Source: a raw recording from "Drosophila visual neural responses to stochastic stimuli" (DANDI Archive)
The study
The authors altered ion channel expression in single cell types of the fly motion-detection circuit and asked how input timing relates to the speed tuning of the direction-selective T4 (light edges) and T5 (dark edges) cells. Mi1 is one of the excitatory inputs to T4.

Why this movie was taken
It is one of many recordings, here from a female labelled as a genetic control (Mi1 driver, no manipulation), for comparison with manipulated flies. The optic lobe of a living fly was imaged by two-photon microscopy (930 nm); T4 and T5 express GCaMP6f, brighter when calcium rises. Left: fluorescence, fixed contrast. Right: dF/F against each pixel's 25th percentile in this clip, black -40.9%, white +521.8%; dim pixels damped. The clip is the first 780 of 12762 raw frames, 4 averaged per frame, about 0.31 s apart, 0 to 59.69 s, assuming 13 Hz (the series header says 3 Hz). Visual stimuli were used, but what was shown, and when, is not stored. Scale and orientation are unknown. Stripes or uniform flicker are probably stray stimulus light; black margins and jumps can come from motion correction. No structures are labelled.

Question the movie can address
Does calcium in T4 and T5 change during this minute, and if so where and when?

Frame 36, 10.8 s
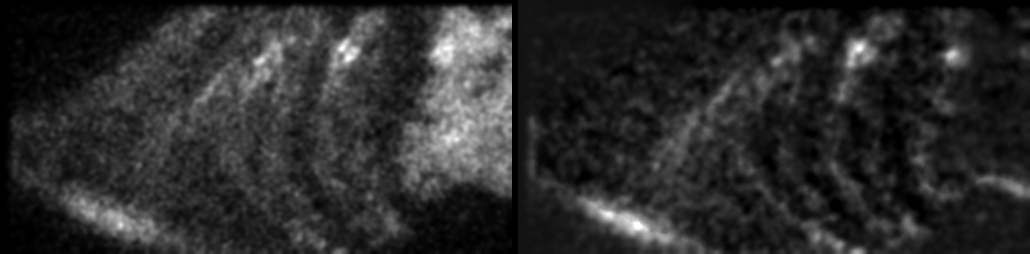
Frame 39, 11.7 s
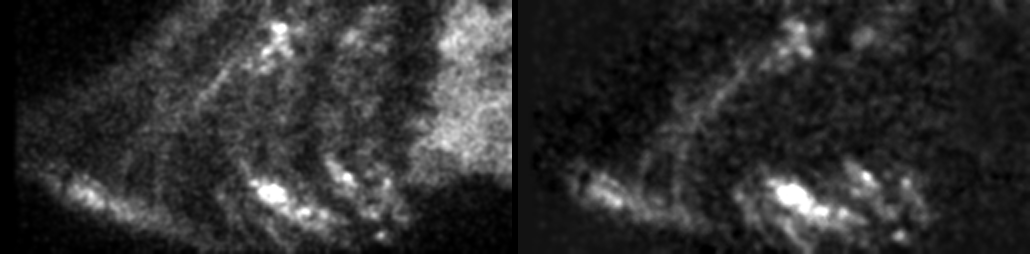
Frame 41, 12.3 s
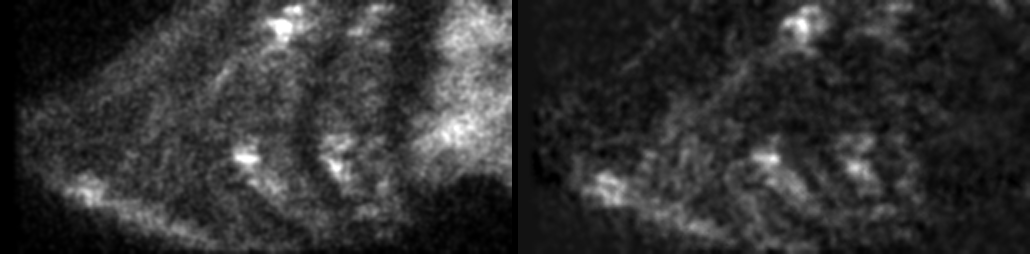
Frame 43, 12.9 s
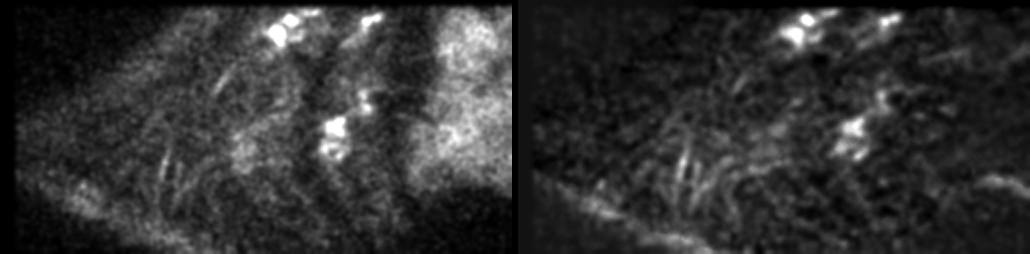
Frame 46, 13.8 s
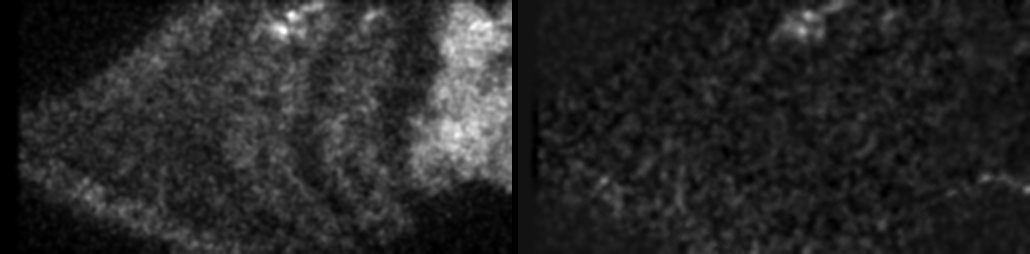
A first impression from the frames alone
The lower strip responds on alternate sweeps although terminals respond on all of them. The lower strip more than doubles its fluorescence around 11, 34 and 59 s but stays at rest during the strong terminal sweeps at 23 and 47 s, when the other strip rises weakly. Light and dark edges driving T4 and T5 separately would produce this, and each strip would then identify the cell type behind mixed terminal signals. If so, one plane could separate the T4 and T5 contributions without separate labelling. The large size difference between the strips is itself unexplained. It could reflect depth, expression, cell-type gain or focus.

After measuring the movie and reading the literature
Two fly motion layers split light from dark
In one living fly, one input layer of the motion-detecting circuit lit up only in the three periods when the scene was brightening and the other only in the two when it was darkening, as expected for light-edge (T4) and dark-edge (T5) cells, while their shared output zone lit up in all five.

Some tests cannot be run here: there is no stimulus log, no T4-only or T5-only driver, no axial stack, and just five sweeps from the first 780 of 12762 raw frames. The cell names below are therefore inferred.

T4 dendrites sit in the deepest medulla layer and T5 dendrites in the innermost lobula layer, and both send axons to the lobula plate (PMC5582866). This plane appears to catch all three.

The first reader's observation holds in 5 of 5 sweeps. The lower strip rises in three of them, around 11, 34 and 59 s, in 20 of 20 tiles, and in 0 of 20 tiles in the two others. The upper strip responds in those two, in 33 and 25 of 34 tiles, and in 0 of 34 in the first three. The terminals respond in all five. The split survives a baseline that follows stray light. It does not follow lateral displacement, and a focus change would not explain two strips in one plane behaving oppositely. Smoothing and averaging cannot create it. Motion correction damages two frames near 12 s and accounts for part of the signal shape there, not the response.

The missing stimulus can be partly read from tissue-free corners, which brighten and darken over several seconds and stay bright while the tissue rests. The lower strip is active only while that light rises and the upper only while it falls. This fits light edges driving T4 and dark edges driving T5. Moving edges rather than a slow brightness change remain an inference: ordered activation along a strip is seen in one other fly, not clearly in this one.

Several measurements qualify the picture. Both further flies with a usable strip prefer brightening, but in one of them the end of the strip also responds to the first darkening, by about 10 SD. The darkening-preferring strip was seen in one fly only. The soma region responds clearly to brightening alone, though both cell types should be there, and the lower strip rests slightly higher when the screen is bright.

The further claim, that the strips identify the cells behind each terminal signal, is only partly supported. Terminals are active at about 9, 37 and 57-58 s with little or no strip signal. Laboratories already assign terminals by their response to light and dark edges (PMC13211874). The weaker upper strip is partly matched by weaker terminal responses to darkening; its cause is untested.

The polarity split is established knowledge (nearest opened paper PMC5582866), and T5 dendrites have been imaged in the lobula (PMC8371135). The source paper could not be opened. What is left is a clear one-fly view of both layers together, and a hint that stray light can stand in for a missing stimulus log.

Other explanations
1) Direction or retinal position rather than polarity. For: some terminal events have no strip signal, and edge direction is unknown; with 5 sweeps direction could be confounded with polarity. Against: both layers hold all four direction subtypes (PMC5582866) and the strips sort by the sign of light change in 5 of 5 sweeps. About 5% as main cause. 2) Slow whole-field brightness change rather than moving edges. For: only total light is recovered. Against: ordered activation along the strip in rec_15983046; in the main movie the strip bins peak nearly together, without clear order, so this is not excluded there. About 8%; the polarity split would still stand. 3) Focus or lateral movement: opposite behaviour of two strips in one plane, no effect of moved ROIs, weak correlation with shift. Axial movement was not measured directly. About 1%. 4) Stray light in the detector: regressed out without effect, wrong sign for the upper strip. Below 1%. 5) Same cell type, badly sectioned: each strip is silent in the sweeps that drive the other. About 1%.

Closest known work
Nearest: PMC5582866 (opened). It states that T4 dendrites lie in the most proximal medulla and respond to brightness increments, T5 dendrites in the innermost lobula and respond to decrements (citing Maisak et al. 2013), both projecting to the four lobula plate layers, and uses ON and OFF edges to separate them. Same: anatomy, polarity rule. Differs: records in the lobula plate, not both dendritic layers in one plane. PMC8371135 (opened): GCaMP6f imaged from T5 dendrites in the lobula, with OFF and ON receptive fields; no T4 layer alongside. PMC13211874 (opened): assigns terminals to T4 or T5 with moving ON and OFF edges and a contrast selectivity index; terminals only. PMC6338461 (abstract only): ON and OFF edge connectomes. Maisak et al. 2013 was not found, and is known here through citation. Left as new: only the view of both layers and terminals together in one plane, and use of stray light to recover polarity; neither adds new biology.

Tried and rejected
A check failed (missing module). Correlating strip signal with the derivative of stray light gave -0.52 for the upper strip (none of the circular shifts as strong) but only +0.28 for the lower, not significant (0.13 of shifts as strong); strip responses are brief within long ramps and frame 40 distorts the derivative, so sweep windows were used. The first step baseline took the brighter neighbouring rest level and could have hidden a lower-strip darkening response of up to about 25 units; a baseline following stray light was run and still gave only +6 and +11, below the null of 20. A first draft said responses visibly travel along the main movie's strips; the bin peak times do not show a clear order, so that was dropped. A claim of no crosstalk was also dropped because of rec_15983046. EXCERPTING AND PROCESSING: 1 px smoothing and averaging of 4 raw frames cannot create opposite signs in two strips, but limit timing to 0.31 s; motion correction corrupts frames 39-40. The clip is 780 of 12762 raw frames, so only five sweeps were tested, not the full recording.

